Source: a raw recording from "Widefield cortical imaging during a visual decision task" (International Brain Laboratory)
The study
Live widefield calcium imaging of the dorsal cortex in head-fixed mice that turn a wheel to report which side a visual grating is on. Gratings vary in side and contrast; each trial ends in reward or error.

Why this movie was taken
It is one excerpt from a collection of such sessions in different mice, made to record cortex-wide activity during the task. It was not chosen for what it shows and may be uneventful. Left panel: fluorescence under 470 nm light. Right panel: change from the excerpt's mean (mid-grey none, white +6%, black -6%), not corrected for blood flow, so vessel and blood signals can mix with calcium signals. 417 frames, 0 to 40.0 s (about 0.1 s apart), one contrast throughout. Scale, orientation, mouse line and indicator are not recorded. Grating onsets (reward or error time): 0.5 s left 0% (reward 0.9); 4.0 right 12.5% (error 4.4); left 12.5% at 8.2 (reward 8.6), 13.1 (13.4) and 16.9 (17.1); left 25% at 19.9 (20.1), 24.9 (25.2) and 28.0 (28.2); 32.8 left 100% (33.0); 38.3 left 25% (38.5).

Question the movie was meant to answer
Does fluorescence across the dorsal cortex change over the excerpt, where, and does any change relate in time to gratings, wheel responses or outcomes?

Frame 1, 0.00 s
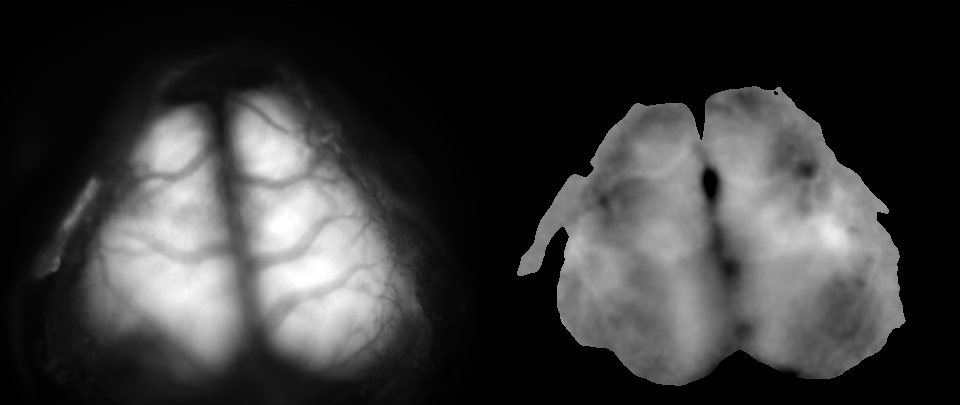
The dorsal cortex of an awake mouse is waiting for a grating, with activity already unevenly spread across both hemispheres. Calcium enters cortical neurons as they fire, and the indicator, whose identity and cell type are not recorded, turns the pooled signal of many cell bodies and neurites into fluorescence. Surface veins cross each hemisphere toward the midline sinus, their blood absorbing light. The narrow end is probably frontal, with motor areas there, somatosensory cortex mid-laterally and visual cortex at the broad end.

In other mice, a grating first excites visual cortex opposite its side, then wheel movement and outcome engage much wider cortex. This excerpt tests whether such changes follow ten gratings, mostly on the left.

At 0.5 s before the first, zero-contrast trial, most cortex lies near its excerpt mean. One hemisphere, the one without the shaded posterior-lateral corner, has a mid-lateral patch clearly above the mean, perhaps somatosensory activity from posture or whisking. Both hemispheres are lower in frontolateral and posterolateral cortex, so visual cortex is probably not strongly active. The midline falls furthest, in spots along the sinus, which suggests changing blood volume or brain motion rather than neuronal silence. One frame cannot separate ongoing activity from the aftermath of an earlier trial.

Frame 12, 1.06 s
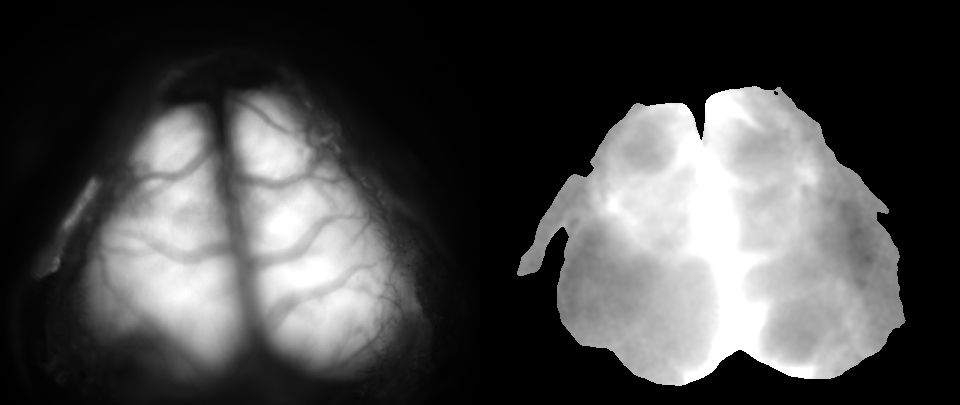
Two bouts of cortical activity bracket this rewarded zero-contrast trial. By 0.19 s, before the 0.5 s onset, posteromedial cortex, probably retrosplenial, flares on both sides of the midline and fades by 0.67 s. A grating cannot have caused that; an internal state change or movement is likelier. The mid-lateral patch peaks near +5% around 0.38 s, then weakens as activity appears along the same hemisphere's frontolateral edge and in a weaker patch opposite, perhaps sensorimotor activity around the wheel turn.

Near reward at 0.9 s central and frontolateral cortex of the shaded-corner hemisphere joins, and by 1.06 s medial cortex exceeds +6% along its whole length. Visual cortex of the other hemisphere climbs from about 2% below its mean at 0.29 s to nearly 2% above by 0.67 s. That climb starts before onset on a trial without contrast, so visual cortex can change by this much with no grating to see. Turning or reward-related licking probably engages motor and medial cortex. But the sinus itself flips from strongly negative to strongly positive, and the rise spreads into the mouths of its veins. That speed suggests brain motion, or scattered light from medial cortex, besides any blood change.

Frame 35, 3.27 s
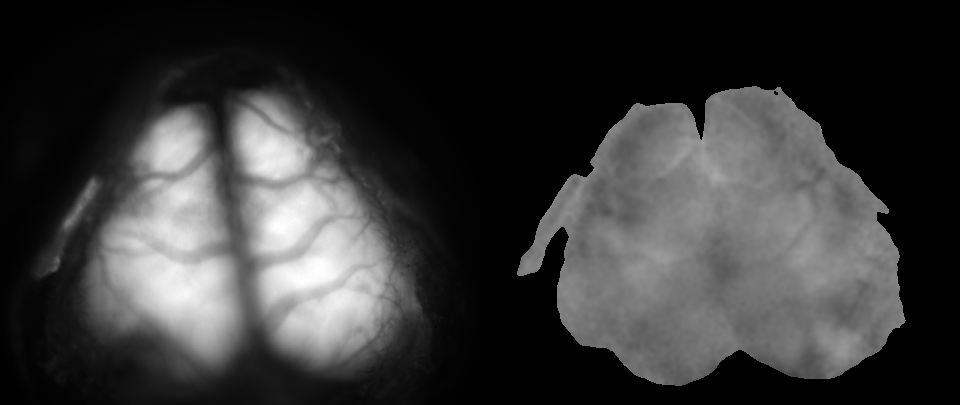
Cortex stays engaged for about 1.6 s after reward, then quiets together before the next grating. A central patch, more medial than the earlier mid-lateral one and probably limb sensorimotor, flares in the same hemisphere from 1.44 s, peaks near 1.83 s at or beyond +6% and persists to 2.50 s, stronger than its counterpart opposite. The earlier mid-lateral site is then below its mean, so a different area has taken over rather than the first one returning. Posterolateral cortex of the same hemisphere rises too; with a zero-contrast grating, movement or arousal is a likelier driver than vision. Rounded frontal areas stay comparatively low on both sides, so this is not a uniform gain. Licking or postural adjustment probably drives the sensorimotor part, but behaviour is not shown.

The midline excess narrows to the sinus, swells again at 2.12 s and vanishes by 2.50 s while cortex remains high. That separation strengthens the case for motion or blood there. Most cortex then drops to near its mean by 2.88 s and slightly below by 3.27 s. The fast fall suits ending activity and calcium clearance; delayed blood inflow, which absorbs light, may deepen it.

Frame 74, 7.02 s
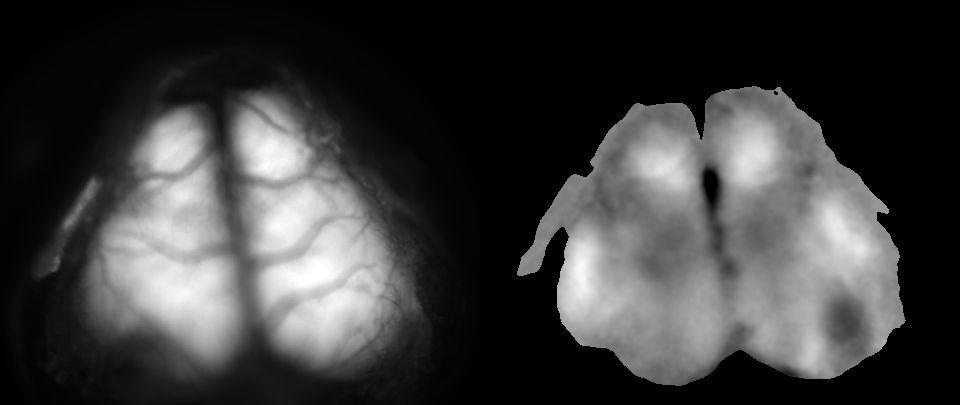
The retrosplenial cortex responds soon after the right 12.5% grating, and sensorimotor cortex follows the error. Visual cortex is already raised before the 4.0 s onset; a patch in the hemisphere without the shaded corner is sharpest at 4.13 s but began earlier, so it is not clearly evoked. At 4.23 to 4.33 s posteromedial, probably retrosplenial, cortex brightens on both sides of the midline, before the 4.4 s error. The grating, a start cue or the coming turn could drive this, since the standard task plays a tone at grating onset [PMC8137147]. By 4.52 s, just after the error, the rise has spread more evenly over both hemispheres, so turning or arousal fits that stage.

Paired frontolateral patches exceed +6% at 5.10 to 5.19 s, larger in the hemisphere with the shaded corner, and are gone by 5.77 s, probably limb or orofacial areas engaged by movement after the error. By 6.35 s the same sites and cortex medial to them lie below the mean, perhaps through delayed blood inflow, while frontal and lateral areas rise on both sides. From 6.54 s a round posterolateral, probably visual, site in the hemisphere without the shaded corner falls clearly below its mean. The sinus stays strongly negative from 5.19 s as these patterns change, suggesting a sustained brain shift or blood change.

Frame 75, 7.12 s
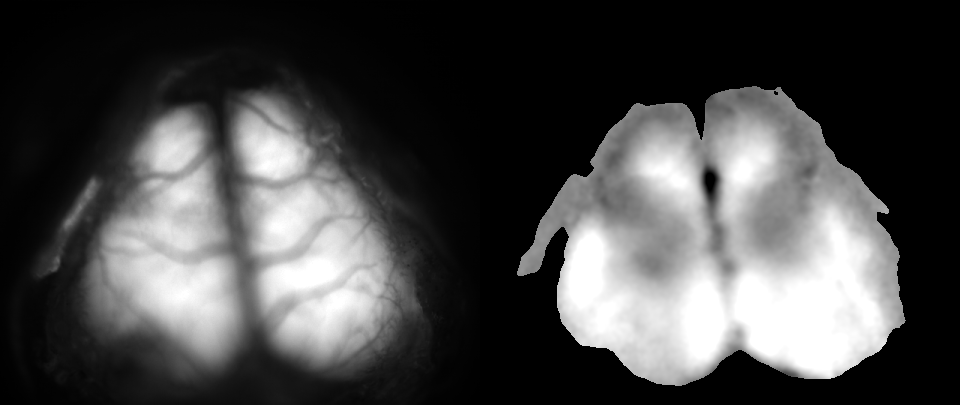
Posterior cortex ignites on both sides within one 0.1 s frame, more than a second before the next grating at 8.2 s, so that grating cannot have triggered it. Posteromedial, probably retrosplenial, cortex jumps from slightly above its mean to beyond +6%, echoing the flare before the first grating. The rise spreads across probable visual cortex, more strongly in the hemisphere without the shaded corner; there, a round posterolateral site that was clearly below the mean is swept up to near the ceiling. Lateral patches strengthen too, while central, probably limb somatosensory, cortex rises only modestly and stays near its mean.

Blood flow changes too slowly for this step, and the sinus stays dark anteriorly, so synchronous neuronal firing is the likeliest cause. In other mice, movement or arousal can activate visual and retrosplenial cortex without a stimulus; a spontaneous cortical event, or a visual change not listed, is also possible.

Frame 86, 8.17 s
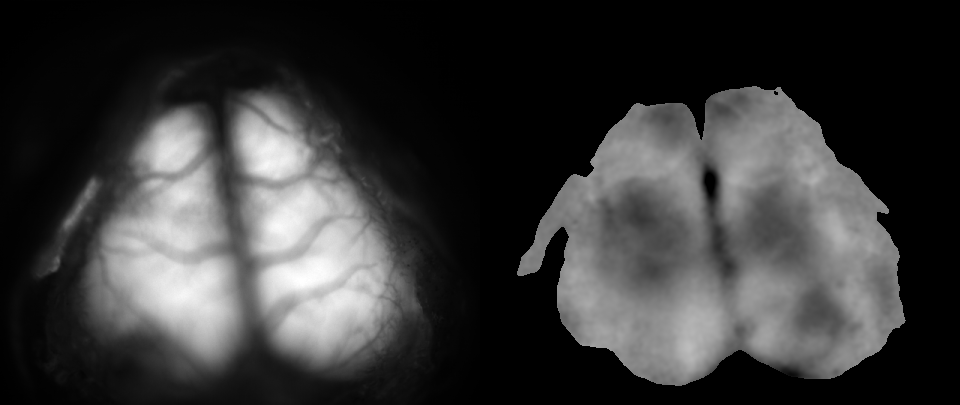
The posterior cortical event burns out before the next grating, ending first at the midline and last in lateral visual cortex. At 7.31 s probable visual cortex of the hemisphere without the shaded corner is saturated beyond +6%. By 7.50 s the activity has contracted posterolaterally, while central somatosensory cortex catches up to a more even rise. Most cortex then falls steeply by 7.69 s, leaving a shrinking focus at the lateral visual border that is nearly gone by 7.98 s. This ordered retreat favours a neuronal event, perhaps passing from retrosplenial and primary visual cortex to higher visual areas.

Posteromedial cortex dips on both sides of the sinus at 7.79 s and recovers by 7.98 s, too briefly for blood flow alone; probably suppressed firing after the burst, or brain motion. At 8.17 s, just before the left grating, the round posterolateral site is below its mean again, as are paired central areas. Visual cortex is still falling by about 2% per frame as this trial starts, so it offers no steady baseline and a weak response could be hidden in the fall.

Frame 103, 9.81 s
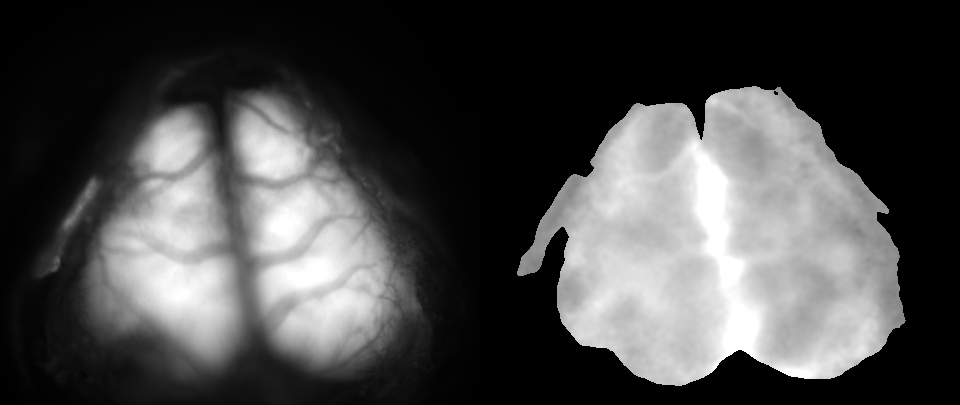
The rewarded left 12.5% trial opens with a fall in visual cortex already under way, then a retrosplenial rise before reward and a broad rise after it. The fall began before the 8.2 s onset, as the earlier burst ended, and by 8.37 to 8.46 s both probable visual cortices are well below their means, most deeply in the hemisphere without the shaded corner. A small mid-lateral patch flares there, perhaps whisker somatosensory cortex during wheel movement. No focal visual excitation appears. The dip, where the burst was strongest, may be delayed blood inflow, possibly with post-burst suppression; either could mask a weak response. At 8.46 to 8.56 s posteromedial, probably retrosplenial, cortex climbs on both sides while the anterior sinus is still below its mean, as on the preceding error trial. A cue or the coming turn could drive it.

At reward the sinus flips strongly positive, as at the first reward, whereas after the error it was only briefly positive. Its width then fluctuates, too fast for blood alone and probably brain motion. Frontolateral cortex of the same hemisphere has a focus at 9.04 to 9.23 s, plausibly orofacial. Visual cortex recovers by 9.52 s, and by 9.81 s most cortex is raised, with rounded frontal areas lagging as after the first reward. Shared movement or arousal is the likeliest driver.

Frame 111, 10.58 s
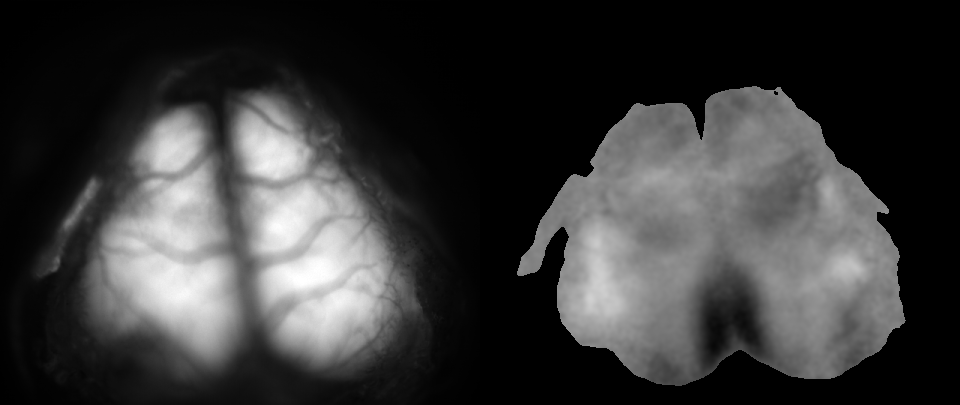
The cortex leaves its post-reward state region by region, with posteromedial, probably retrosplenial, cortex going quiet most strongly. About 1.5 s after reward the broad rise weakens, and the sinus excess disappears within 0.2 s by 10.10 s, again suggesting that brain motion ended. A frontolateral spot and a band reaching the posterolateral edge, perhaps along the parietal–visual border, stand out in the hemisphere with the shaded corner.

As these fade, a midline dip spreads, then deepens posteriorly beyond -6% by 10.48 to 10.58 s. Its two lobes lie in cortex beside a lighter midline, so the sinus alone cannot explain it. Synchronised loss of retrosplenial firing is likely, with calcium clearance setting the fall, though delayed blood inflow may deepen it. Meanwhile mid-lateral, probably somatosensory, patches stay raised on both sides, so this is not global quieting. No grating is due until 13.1 s; an internal or movement-state switch is likelier.

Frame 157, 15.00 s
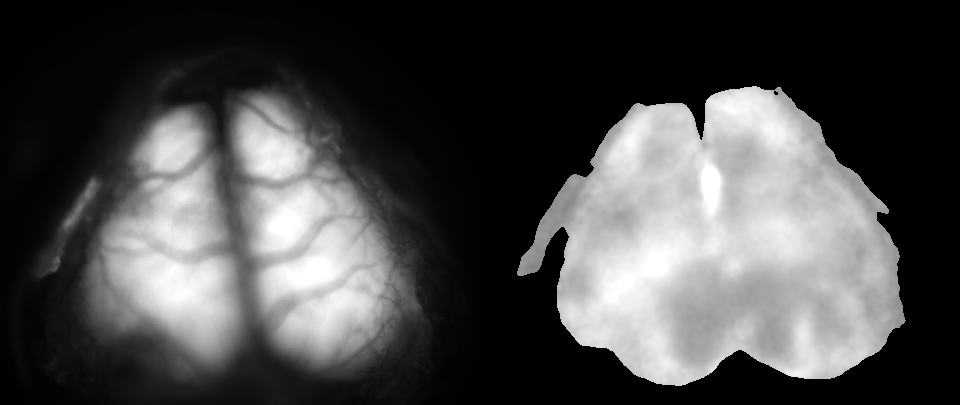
The cortex goes through unstable quiet, then retrosplenial cortex responds soon after the left 12.5% grating and broad cortex engages after the reward. The retrosplenial dip clears by 10.77 s, within about 0.2 s, which favours a brief loss of firing over slow blood inflow. As it clears, the posterolateral, probably visual, site of the hemisphere without the shaded corner falls instead, recovers by about 11.5 s, and is low again at 12.02 s with paired central areas. A broad rise with the sinus and veins at 12.31 s has no task event and is probably a brain shift.

Visual cortex rises before the 13.1 s onset, with a focus in that same hemisphere fading by 13.37 s, so it is not clearly evoked. From 13.27 s paired retrosplenial areas brighten, before reward at 13.4 s. They stay raised at 13.46 s although the sinus and veins abruptly darken, so this is probably firing rather than motion. The sinus then flips positive, as on both earlier rewarded trials. At 14.23 s it stays beyond +6% while medial cortex is near or below its mean, which weakens my scattered-light explanation and favours motion or blood. By 15.00 s, 1.6 s after reward, parietal, lateral and frontal cortex rise broadly as the sinus excess shrinks, while retrosplenial cortex lags. Continued licking or arousal probably drives this.

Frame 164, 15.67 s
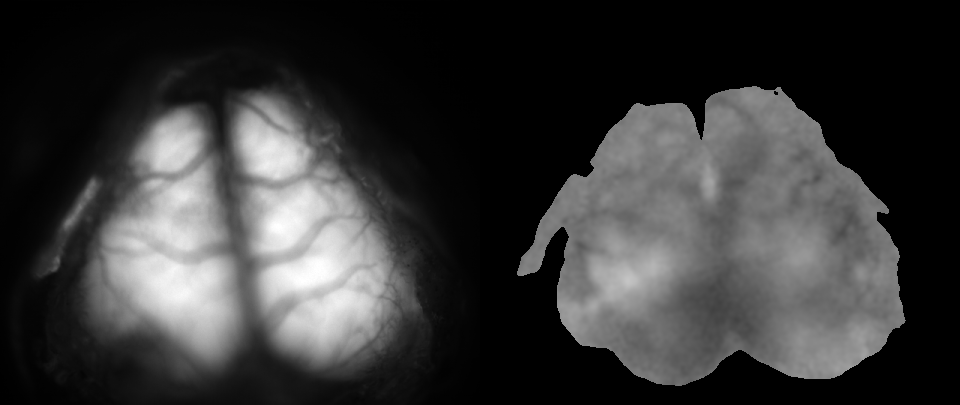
The cortex ends its post-reward engagement about 1.7 to 2.3 s after reward, much as it did after the first two rewarded trials. The broad rise peaks at 15.10 s, with frontal and parietal cortex near or beyond +6%, then falls to around or slightly below the mean by 15.67 s, more than a second before the next grating. Calcium clearance as firing drops could give this overall pace, though blood inflow may contribute.

Posteromedial, probably retrosplenial, cortex leads the fall and goes lowest on both sides, as after the previous reward. A parietal band toward the lateral visual border, in the hemisphere with the shaded corner, outlasts its neighbours, so activity there is probably sustained locally.

The sinus excess spreads along the midline at 15.10 s, turns sharply negative anteriorly one frame later, and is positive again by 15.38 s. Blood volume cannot reverse that fast, so a brief brain shift is likely, perhaps from licking or posture, and part of the cortex-wide drop at 15.19 s may share it.

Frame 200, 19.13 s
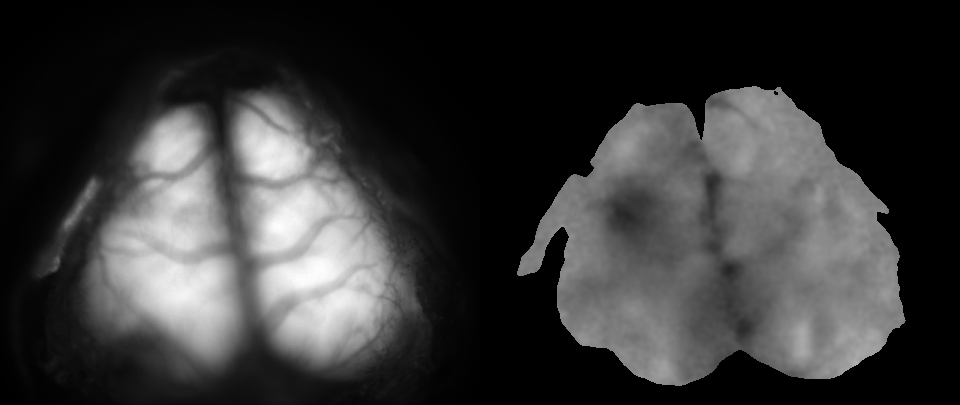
The cortex enters this rewarded left 12.5% trial from a deep low, and again engages broadly only after the outcome. At 16.25 s almost all cortex and the surface veins fall below the mean, so blood inflow or brain motion probably adds to reduced firing. Just before the 16.9 s onset, paired central, probably limb sensorimotor, areas and posterolateral visual cortex are lowest. Retrosplenial cortex is relatively spared from about 16.83 s, so its advantage starts slightly too early to be called evoked.

Visual cortex is still below its mean on both sides at 17.40 s, with no focal response. The sinus turns positive at 17.02 s and saturates by 17.21 s, with the posterior edge rising too. The first step comes before the 17.1 s reward, so wheel turning fits better than reward licking, although licking may prolong it.

The broad rise peaks at 18.56 s, about 1.5 s after reward. A focus appears near the central low site in the hemisphere without the shaded corner, perhaps one-sided limb movement. Retrosplenial cortex dips on both sides by 18.85 s. At 19.13 s the focus is gone, the approximately matching opposite site has dipped, and retrosplenial cortex is still low.

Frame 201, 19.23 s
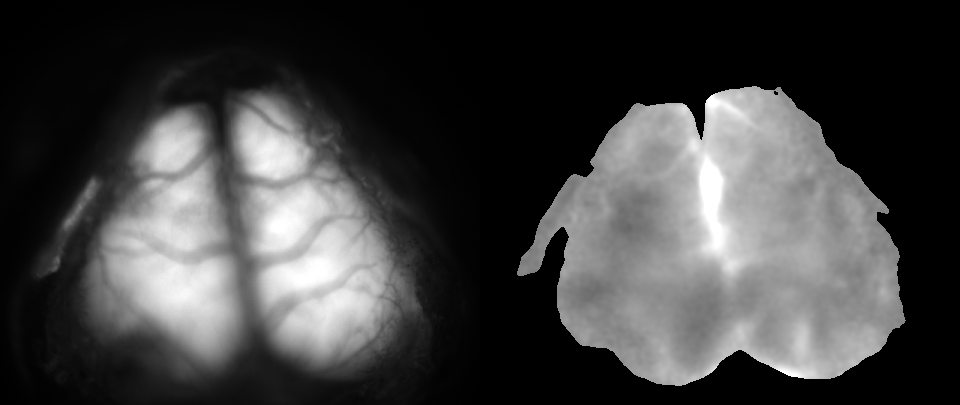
The brain probably moves abruptly here, so most of this change is mechanical rather than a new burst of firing. Within 0.1 s the anterior sinus flips from below its mean to beyond +6%. Frontal surface veins on both sides and the posterior edge of the hemisphere without the shaded corner brighten with it. Blood cannot leave these vessels that fast, and they hold no neurons. No clear dark edge borders the bright sinus, and vessels lose a little contrast, so a slight vertical or focus shift, letting cortical light spill over the vessels, fits better than a sideways slide.

Most cortex also rises modestly, which could be the same shift or the onset of movement-related activity. The central dip in the shaded-corner hemisphere becomes shallower but survives, and retrosplenial cortex stays relatively low, so both probably reflect real reduced activity.

This flip comes about 2 s after reward and 0.7 s before the next grating, so the sinus signal is not tied to outcomes alone; licking, posture or wheel movement could each cause it.

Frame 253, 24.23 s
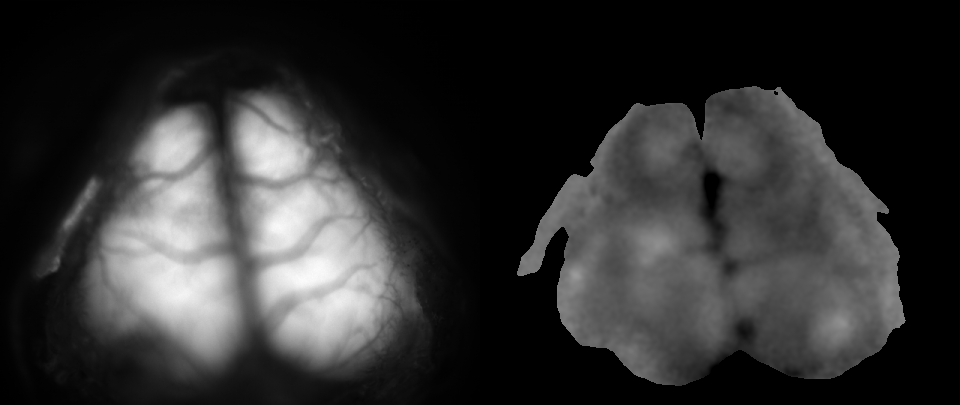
Retrosplenial cortex goes quiet just before a left 25% grating and recovers around its onset, and the rest of the cortex engages after the reward. At 19.71 s a deep wedge covers posteromedial cortex on both sides of the sinus. It starts clearing by 19.81 s, before the 19.9 s onset, so the recovery is not clearly evoked. At 20.10 s both hemispheres are fairly even and near or slightly below the mean, with no focal visual response. By 20.87 s paired frontolateral patches rise, stronger in the shaded-corner hemisphere, while posterior cortex falls below the mean. Similar patches followed the error, so they are not error-specific; licking or limb movement probably drives orofacial or forelimb sensorimotor areas.

Most cortex rises by 21.73 s and peaks near 22.0 s, a little later than the usual 1.5 s lag, though central areas stay lower. It is near its mean by 22.60 s. A central patch in the shaded-corner hemisphere then flares to about +3% near 23.75 s, with no task event, perhaps through limb or postural movement. By 24.23 s most cortex and the sinus are low, so blood or motion probably contributes. What remains of that patch and the opposite round posterolateral, probably visual, site stand out before the 24.9 s grating, so this local activity is not stimulus-evoked.

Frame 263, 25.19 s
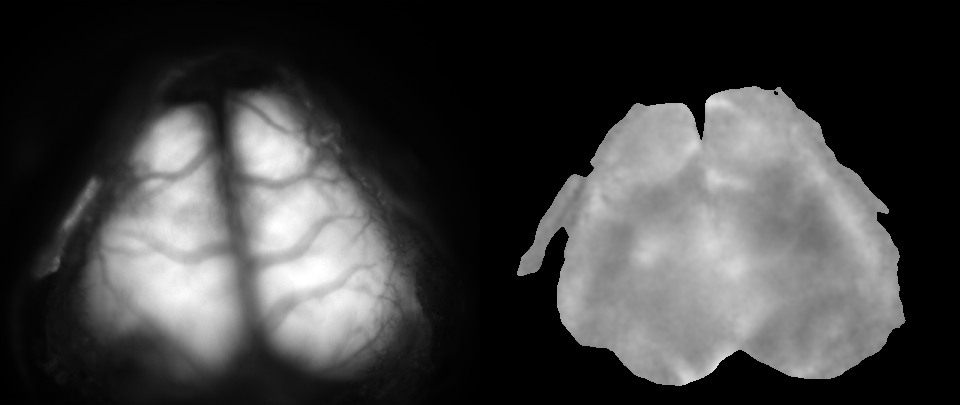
The cortex prepares locally before this left 25% grating, then shifts broadly around the wheel response, again without a focal visual response. In the shaded-corner hemisphere, the central, probably limb somatosensory, patch sharpens by 24.52 s and survives to 25.19 s, so it reflects sustained local activity, perhaps from posture or limb movement. The opposite posterolateral visual site is raised until 24.71 s, then blends into its surroundings and is slightly lower than them by 25.19 s, 0.3 s after onset.

A lateral strip in that hemisphere, perhaps whisker or orofacial cortex, and posterior cortex begin rising by 24.90 s, too early for the grating, while nearby central cortex stays low until 25.00 s.

By 25.19 s nearly all cortex exceeds its mean and the strongly negative sinus has flipped to positive over much of its length, so brain motion probably inflates the rise. This coincides with reward at 25.2 s, too early for reward-evoked licking; wheel turning or anticipatory licking fits better.

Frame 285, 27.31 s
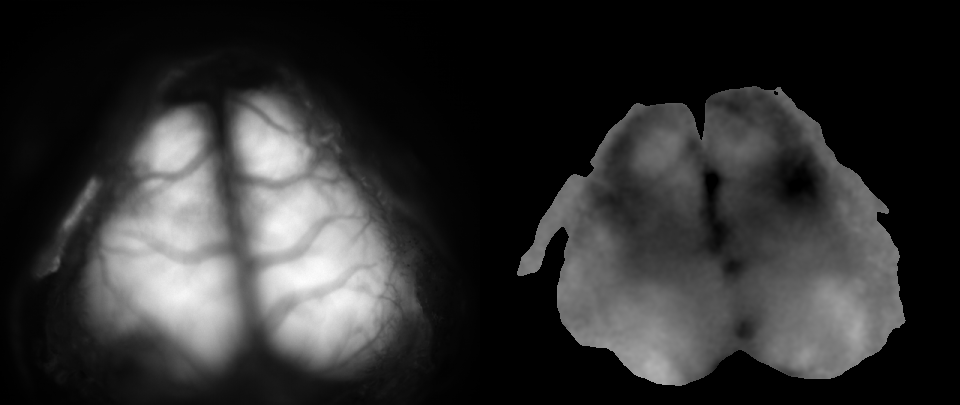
The cortex passes from a brief burst at reward to frontolateral activity, then to a late broad rise that is weighted posteriorly. At 25.38 s the whole midline and much of frontal cortex flare, probably turning or licking with brain motion. Frontolateral, probably limb or orofacial, cortex is most raised in the shaded-corner hemisphere and remains so at 25.58 s; by 25.87 s the other side joins weakly. Both sites begin falling below their means by 26.63 s. Delayed blood inflow could follow such activation, as after the error, but the later dip is deepest, about -6%, where the earlier rise was weaker, so locally reduced firing probably contributes.

The post-reward rise comes slightly late, about 1.7 s after reward: average cortex climbs roughly 2% from its trough to a peak at 26.92 s, strongest in posterior cortex on both sides. By 27.31 s much of the frontal and central cortex has dropped while lateral visual cortex stays slightly raised. This is 0.7 s before the next grating, so movement or arousal is a likelier cause than that stimulus.

The sinus saturates at 25.38 s and again at 25.87 s, fades, then turns strongly negative, so brain motion or blood probably deepens the medial fall.

